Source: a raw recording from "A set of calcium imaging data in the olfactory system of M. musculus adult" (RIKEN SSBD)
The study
Two-photon GCaMP imaging in living adult mice of olfactory sensory neurons and of mitral/tufted cell dendrites in olfactory bulb glomeruli, under controlled nasal airflow. Across the collection, airflow rate, odor, dilution, and periodic versus continuous airflow are varied.

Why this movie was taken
It is one trial of a concentration series, here butyric acid 1:100 (name and dilution inferred from the file label) in a tracheotomized mouse. The indicator is GCaMP3 (brighter when calcium rises), in mitral/tufted cell dendrites (inferred). Artificial sniffing runs at one cycle per 0.6 s (inferred). Odor times were not recorded; onset at about 55 s is inferred from sampled trials of the series. Both panels show the same 509 x 24 µm strip, 0.66 µm per pixel. Top: fluorescence, fixed contrast. Bottom: dF/F against the mean of 48-53 s: black no change, red +30%, yellow +80%, white +150% or more, blue -25%, cyan -50%. There are 207 frames, 0.106 s apart, from 48.0 to 69.8 s of a 73 s recording. Each averages 3 scans; dF/F is blurred (4 µm), the scale can clip, and motion, bleaching and detector offset are uncorrected. No glomerulus is labelled.

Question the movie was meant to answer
Does fluorescence along this strip change around odor presentation, and if so where, when and in which direction?

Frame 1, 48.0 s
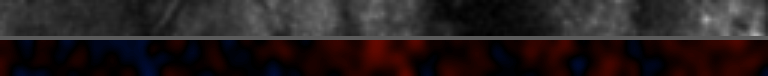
The strip crosses the glomerular layer of the olfactory bulb in a living mouse, where mitral and tufted cells send apical dendrites into glomeruli. From other work, each glomerulus collects axons from sensory neurons expressing one odorant receptor. These axons release glutamate onto the dendrites, while periglomerular and short-axon cells shape the response through inhibition. Calcium enters the dendrites through glutamate receptors and voltage-gated channels, and GCaMP3 brightens as it rises, lagging and smoothing the electrical activity.

Here the tracheotomy separates breathing from nasal airflow, so artificial sniffs, about one per 0.6 s, set when air reaches the epithelium. Butyric acid should arrive near 55 s, testing which glomeruli are excited or suppressed.

For now the dendrites are at rest, with the airflow probably already cycling. Patches of labelled neuropil, brightest at one end of the strip, are separated by a darker gap and are probably glomerular tufts, though resting brightness reflects indicator and dendrite density as much as calcium. The tuft just before the dark gap sits slightly above its own baseline, by about 7%, while its neighbours scatter weakly around zero. That could be spontaneous or sniff-driven activity, but a single frame cannot separate these from noise or slight tissue motion.

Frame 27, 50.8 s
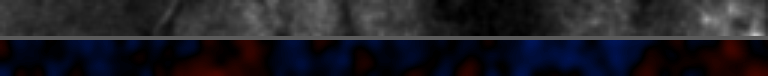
The mitral/tufted dendrites are still at pre-odor baseline, but their calcium already follows the artificial sniff. The brightest end of the strip, the tuft beyond the dark gap and the tuft just before it rise and fall by about 5–10% every 0.6 s, with no lasting trend. The tuft before the gap, slightly raised at the start, peaks again near 48.6, 49.2 and 49.8 s, so its first elevation was one phase of this cycle.

The bright end leads, and the two tufts beside the gap follow by slightly less than 0.1 s, which makes neighbours look out of step in single frames. Tufts on the far side of the strip are much less modulated, by about 1–2%. Such glomerulus-specific strength and timing suggest sensory input driven by clean airflow. In other studies, airflow alone activates sensory axons in about half of the glomeruli (PMC13116878). Slight axial tissue motion could add to these small swings, but the unequal strength and delay between tufts make it a poor sole explanation.

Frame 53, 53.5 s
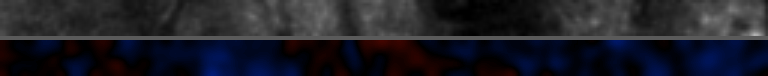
The mitral/tufted dendrites remain in their pre-odor state, and their sniff-timed rhythm continues unchanged. The bright end and the two tufts beside the dark gap keep cycling by about 5–10% every 0.6 s, the bright end again slightly ahead, so airflow-driven input to several glomeruli appears steady.

The tuft just past the thin oblique process behaves differently. It stays near baseline or slightly below for most sniffs, then rises by about 14% at 52.7 s, filling its neuropil up to sharp borders, and returns to baseline within about 0.3 s. A burst confined to one tuft suggests shared input or excitation spreading among the dendrites of a single glomerulus, which probably crosses threshold only on some sniffs. The mid-strip tuft, between this tuft and the one before the gap, is briefly about 5% up at 51.6–51.9 s while the tuft past the process is low.

The opposite signs and sharp border argue against uniform tissue motion. No tuft shows a lasting change, consistent with odor not yet having arrived.

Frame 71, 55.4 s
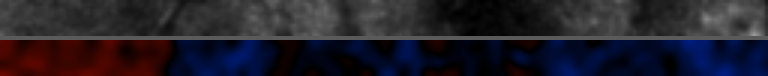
The mitral/tufted dendrites are still cycling with the artificial sniff. The brightest end is high at 53.9, 54.5 and 55.1 s and low between, one peak per 0.6 s, and the tufts beside the dark gap follow it closely. This keeps favouring airflow-timed input.

At 54.5 s the tuft just past the thin oblique process rises by about 15%, filling its neuropil up to its borders, and is back near baseline by 54.8 s. This repeats its burst of 1.8 s earlier, three sniffs before, with the same extent and size. Such containment suggests shared glomerular input, perhaps excitation that needs several sniffs to rebuild, although two bursts cannot prove a rule.

At 55.4 s the dim neuropil on the other side of that process is up about 8%, well above its own swings of 1–3%, while the tuft past the process and the bright end dip. This fits the expected odor arrival, but one moment cannot distinguish a butyric acid response from another baseline swing; it must persist or recur.

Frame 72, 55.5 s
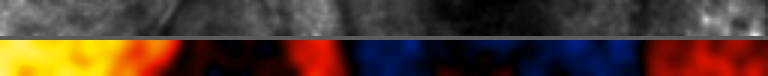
The mitral/tufted dendrites at the strip's dim end are now strongly excited, most likely by the first sniff carrying butyric acid. Their GCaMP3 signal climbs from about 8% to roughly 80% above baseline in 0.1 s, and the raw fluorescence brightens too. The modest rise at 55.4 s therefore now looks like the start of this response rather than another baseline swing.

The calcium rise fills the neuropil and falls off steeply at the oblique process, while the tuft just beyond stays near baseline. That border suggests sensory axons releasing glutamate together within one glomerulus, and its size and sharpness argue against tissue motion.

The mid-strip tuft also rises, to about 25%, and the brightest end to about 20%. Both already exceed their pre-odor peaks, of about 5% and 10%, so weaker odor responses are likely. The tufts on either side of the dark gap are instead about 7% below baseline, no lower than the troughs of their sniff cycle, so inhibition cannot yet be claimed.

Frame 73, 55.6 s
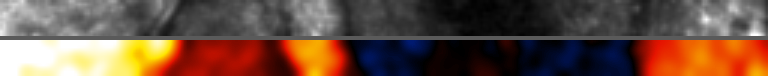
The odor-evoked excitation is still building and now involves more mitral/tufted dendrites. At the formerly dim end, GCaMP3 climbs from roughly 80% to about 150% or more above baseline in 0.1 s over much of the tuft, where the scale clips, so the peak cannot be judged. Such a steep rise probably reflects a synchronous volley of sensory glutamate, amplified by dendritic calcium channels and excitation among the glomerulus's own mitral and tufted cells.

The tuft beyond the oblique process, near baseline a frame ago, is now up about 20%, slightly more than in its two pre-odor bursts. Its fairly even rise favours later or weaker input over light scattered from its neighbour. The mid-strip tuft reaches about 55% and the brightest end about 45%, several times its rhythmic swings, so an odor response there is convincing.

The tuft before the dark gap and the one beyond it stay about 4–5% below baseline, showing that the excitation is selective and not a strip-wide brightening.

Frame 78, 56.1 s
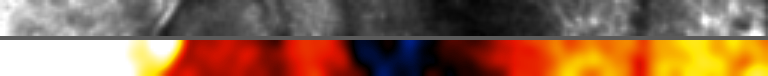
A new set of mitral/tufted dendrites is recruited about one artificial sniff after the first response. The tuft beyond the dark gap stays slightly below baseline until 55.9 s, reaches about 12% at 56.0 s and 60% at 56.1 s, when its fine dendrites brighten in the raw signal. The brightest end, after sagging to about 40%, jumps to about 70% over the same two frames. A second odor-laden sniff probably drives both; the late tuft may need accumulating odor, or early inhibition may have held it back. The earlier selectivity was therefore partly a difference in timing.

The tuft beyond the oblique process peaks near 40% at 55.9 s, then eases. The mid-strip tuft falls from about 55% to 30%, through fading input or perhaps inhibition from neighbouring glomeruli. The strongly driven end stays clipped, hiding any sniff modulation. Only the tuft before the dark gap remains about 5% low, and the small peak it made on each clean-air sniff is missing. That modestly favours suppression of its airflow-driven input, by local inhibition or weaker sensory glutamate release, over a random dip.

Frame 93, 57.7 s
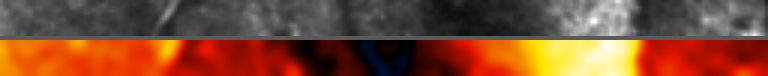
The mitral/tufted dendrites are handing the strongest response from one glomerular tuft to another. At the formerly dim end, GCaMP3 stays clipped until about 56.5 s, then falls to roughly 100% above baseline by 56.9 s and 50% by 57.5 s. Meanwhile the tuft beyond the dark gap swings with the sniff while growing, to about 115% at 56.4 s, then near the clipping level at 56.9 and 57.5 s, with dips to about 90–100% between. The bright end peaks near 65% at 56.7 and 57.3 s and sinks to 30–40% in between and again at 57.6–57.7 s. Peaks one 0.6 s cycle apart strongly favour sniff-driven input.

Because these tufts are still driven, simple odor loss is an unlikely cause of the early tuft's decline. Receptor adaptation is plausible, since sensory glutamate signals often become strongly adapting at higher odor concentrations (PMC8059884); inhibition of the axon terminals is another possibility.

The tuft beyond the oblique process pulses with the sniff, about 54% at 56.6 s and 34% at 57.2 s, weakening each time. The mid-strip tuft returns to near baseline. The tuft before the gap remains slightly low and without its clean-air rhythm.

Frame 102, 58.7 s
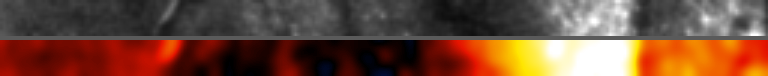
The mitral/tufted dendrites of the two late-responding tufts are following the artificial sniff, while the early responders fall nearly silent. At the bright end, GCaMP3 jumps from about 25% to 60% above baseline by 57.9 s, sinks back by 58.3 s and jumps again at 58.5 s. The neighbouring tuft beyond the dark gap stays above roughly 95%, reaches the clipping level at 58.1–58.2 s, dips, then reaches it again at 58.7 s, trailing the bright end by about 0.2 s. In clean air the same delay was under 0.1 s. Each sniff probably renews sensory glutamate release, and the longer lag could reflect different receptor sensitivity, local inhibition or slower calcium summation.

The formerly dim end keeps fading, from about 50% to 15–20%, although sniffs still drive the others, so adaptation or presynaptic inhibition of its axons remains plausible. The tuft beyond the oblique process nears baseline, with small sniff pulses left. The tuft before the gap has climbed back to baseline but still lacks the 5–8% peaks of its clean-air rhythm, so its sniff-driven input, or the dendrites' answer to it, remains suppressed.

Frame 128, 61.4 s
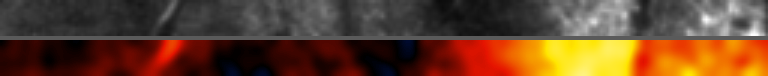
The mitral/tufted dendrites have settled into a sniff-paced response, with only the two late-responding tufts strongly driven. The tuft beyond the dark gap swings between near the clipping level and about 90–95% above baseline on every sniff, and the bright end between about 25% and 65–70%. Peaks recur every 0.6 s with little loss of amplitude. Odor is therefore probably still arriving, and these pathways adapt weakly, although clipping could hide a small decline.

At 60.1 s the bright end is at its trough while its neighbour stands near 135%. The lag between them is steady at about 0.2 s, which argues against shared tissue motion as the driver.

The formerly dim end fades to about 6%. The thin oblique process remains about 20–30% above baseline and pulses with the sniff, so it is probably an active dendrite, though light from its neighbours could contribute. The mid-strip tuft is only about 5% up, with small sniff pulses. The tuft before the gap stays at baseline almost without rhythm. Its lost clean-air peaks, not a deep dip, are the best sign of suppression here.

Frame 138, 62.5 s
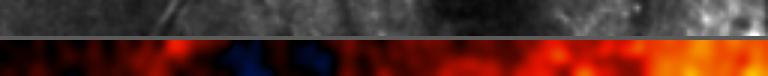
The mitral/tufted dendrites beyond the dark gap have dropped out of the sniff-paced response, probably because butyric acid in the sniffed air fell below what their receptor needs. Their GCaMP3 still averages about 135% at 61.7–61.8 s, then falls to about 95% above baseline at 62.0 s, 57% at 62.2 s and 26% now, far below earlier troughs, as their fine dendrites dim in the raw signal. After so many strong cycles, this looks more like withdrawn input than gradual adaptation, though active inhibition is possible.

The bright end troughs near 30% at 61.9 s, yet jumps to about 78% at 62.2 s before easing to about 50%. One more sniff therefore still drives it, but its neighbour does not follow with its usual lag. Residual odor on a more sensitive receptor could explain this, as could relief from local inhibition or clean-air drive, although its pre-odor swings were much smaller.

The tuft before the gap, flat through the odor, begins to rise, from about 1% to 9% between 62.1 and 62.5 s. That just reaches its pre-odor peaks and may be release from suppression.

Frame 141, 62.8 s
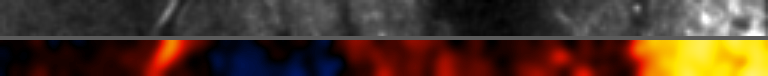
The mitral/tufted dendrites at the bright end are becoming more active just as their neighbours beyond the dark gap fall nearly silent. The bright end's GCaMP3 climbs from about 50% above baseline to 85–90% between 62.5 and 62.8 s, one sniff after its last jump and above its peaks during steady odor. Its trough has risen by a similar amount, so calcium is building on a raised floor more than each sniff is growing. Dwindling odor acting on a sensitive receptor would not, by itself, predict this. Relief from inhibition driven by other glomeruli looks plausible, although weaker odor could also lessen inhibition or adaptation of this glomerulus's own sensory axons.

The neighbouring tuft drops from about 26% to 10% and skips this sniff too, strengthening the case that its input has been withdrawn.

The tuft before the gap, without a rhythm through the odor, is up about 12%, now above its pre-odor peaks. Its rise as its neighbour falls fits a rebound from suppression. The oblique process rises to about 35%, and more in its core. The mid-strip tuft and the one past the process sit only 3–4% below baseline, too shallow to separate suppression from drift.

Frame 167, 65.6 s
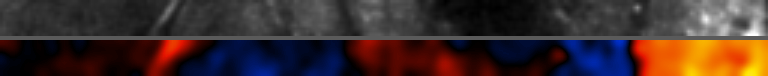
With the odor response over beyond the dark gap, mitral/tufted dendrites on its two sides move in opposite directions. Beyond it, GCaMP3 reaches baseline by about 63.3 s, falls to about 8% below by 64.2 s and stays there, and the clean-air sniff rhythm seen before odor is gone. Lingering periglomerular inhibition, afterhyperpolarization or reduced sensory release could explain this. The mid-strip tuft and the one past the oblique process sit 4–5% low, also without rhythm. Slow drift or bleaching could shift these levels, but would not abolish the rhythm.

The tuft before the gap, which lost its rhythm during odor, instead rebounds. It pulses on every sniff, peaking near 25% at 63.6 and 64.1 s and 20% at 65.3 s, about 0.2 s after each bright-end peak. Release from suppression is the simplest reading, although renewed or stronger airflow-driven input could contribute.

The bright end outlasts its neighbour by more than 2 s. Its sniff peaks hold near 90% to 63.9 s, then shrink to about 65% by 65.7 s, while its troughs sink from about 60% to 36%. This fits slowly waning drive, from residual odor or persistent excitation; sensory glutamate signals can also outlast an odor (PMC8059884).

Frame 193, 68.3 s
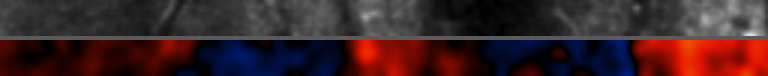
The bulb is drifting back towards its clean-air rhythm, with the bright end's mitral/tufted dendrites still the most excited. Their GCaMP3 pulses on every sniff, with peaks easing from about 64% at 65.7 s to 50% at 68.0 s and troughs from about 31% to 25%. Sniff-timed input therefore continues on a waning drive, through lingering odor or persistent excitation within the glomerulus.

The tuft before the dark gap also pulses each sniff, from about 5–10% up to 15–20%, following the bright end by about 0.2 s. Its peaks therefore fall near the bright end's troughs, and the two look opposed. Before odor that lag was under 0.1 s, so its rhythm has returned stronger and later, favouring recovering airflow-driven activity over a new odor response.

The formerly dim end, flat since its odor response faded, regains a small pulse, reaching about 5% at 65.7 s and 9% by 68.1 s. The dendrites beyond the gap stay about 8% low without clear sniff modulation, although their neighbours on both sides are paced. That supports lasting suppression or depressed input more than focus drift alone. The oblique process fades from about 25% to 10%.

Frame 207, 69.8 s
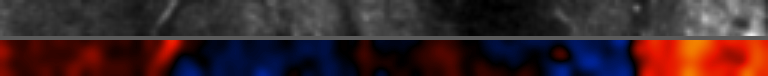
The mitral/tufted dendrites end the record with airflow-timed activity still running, on a calcium level that the bright end keeps most clearly raised. Its GCaMP3 peaks at about 49% above baseline at 68.6 s and 43% at 69.3 s, with troughs near 23% and 16%, and stands at 36% now. The tuft before the dark gap peaks near 15% at 68.9 s and 19% at 69.5 s, when the bright end is low, and is near baseline now. The sniff therefore reaches the two glomeruli's dendrites at different phases.

The formerly dim end now pulses to 12–16%, more than before odor, so its airflow-driven input has recovered or even overshot. The dendrites beyond the gap stay about 7% low, but small sniff pulses lift them to about -1% at 68.9 and 69.5 s, perhaps the first return of their rhythm.

Overall, butyric acid probably evoked one early, fading response, two later sniff-paced responses and weaker transients between them. The tuft before the gap lost its rhythm during odor and rebounded afterwards, while the one beyond it shows a plausible after-suppression. The bright end has not recovered fully, so its response outlasts this movie.

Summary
In each glomerulus, sensory axons expressing one odorant receptor (known from other work) excite mitral/tufted dendrites while local interneurons inhibit them; GCaMP3 reports the resulting dendritic calcium. Before odor, the bright end and the tufts on either side of the dark gap rise and fall by 5-10% on every 0.6 s sniff, and the tuft past the oblique process twice bursts by about 15%. At 55.4-55.6 s, probably the first butyric acid sniff, dendrites at the dim end rise to 150% or more above baseline; mid-strip and bright-end tufts respond more weakly, and the tuft before the gap loses its sniff rhythm. About one sniff later, at 56.0-56.1 s, the tuft beyond the gap is recruited and the bright end rises further. The early tuft then fades from about 56.5 s, to roughly 6% by 61.4 s, while the two late tufts keep responding at sniff pace. From 61.8 s the tuft beyond the gap loses its drive, reaching baseline by 63.3 s and about 8% below it afterwards, with little rhythm. The tuft before the gap instead rebounds to peaks of 15-25%, and the bright end strengthens to peaks near 90% at 62.7-63.9 s, then wanes, still sniff-modulated, to about 35% at 69.8 s.

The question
The movie answers it largely. It clearly shows that fluorescence changes, where and when: strong increases fill the dim-end tuft (55.5 s), the tuft beyond the dark gap (56.1 s on) and the bright end (55.5 s on, highest after 62.7 s), with weaker, brief rises mid-strip and beyond the oblique process. Borders between tufts and their different timing argue against shared motion. Decreases are small: the tuft before the gap dips about 5% at odor onset, and the late dip beyond the gap is about 8%. Loss of the sniff rhythm in each is stronger evidence of suppression than the level, which focus drift or bleaching could shift. In two trials of this strip with another odor, both tufts fall below baseline during odor and rise above it afterwards. Attribution to butyric acid rests on inferred odor timing, without a clean-air trial here, and clipping hides the largest peaks.

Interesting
1. As the tuft beyond the gap loses drive, the bright end strengthens (62.2-63.9 s) and the tuft before the gap rebounds. This could mean relief from lateral inhibition, weaker odor suiting a receptor, or recovering sensory release; in other work, suppressed mitral/tufted calcium was nearly always accompanied by reduced glutamate (PMC8059884). The changes are certain, their cause is not. Test: record odor with a photoionization detector, image glutamate in repeat trials and block GABA receptors locally.

2. The dim-end tuft fades while others stay driven. Receptor adaptation, presynaptic inhibition or local inhibition of the dendrites could explain this. In another study, habituation after 30 s of odor was mostly peripheral (PMC4585128). I am confident of the fade, but not of the mechanism. Test: image calcium and glutamate release in the sensory axons of the same glomerulus, with and without GABA-B blockade.

3. Tufts differ in timing: the tuft beyond the gap starts one sniff late and trails the bright end by about 0.2 s during odor but under 0.1 s in clean air; the tuft before the gap shifts from under 0.1 s to about 0.2 s after odor. Timing may carry odor information. The late start and lags are clear; their origin is not. Test: faster imaging with airflow and breathing recorded, varying sniff rate and concentration.

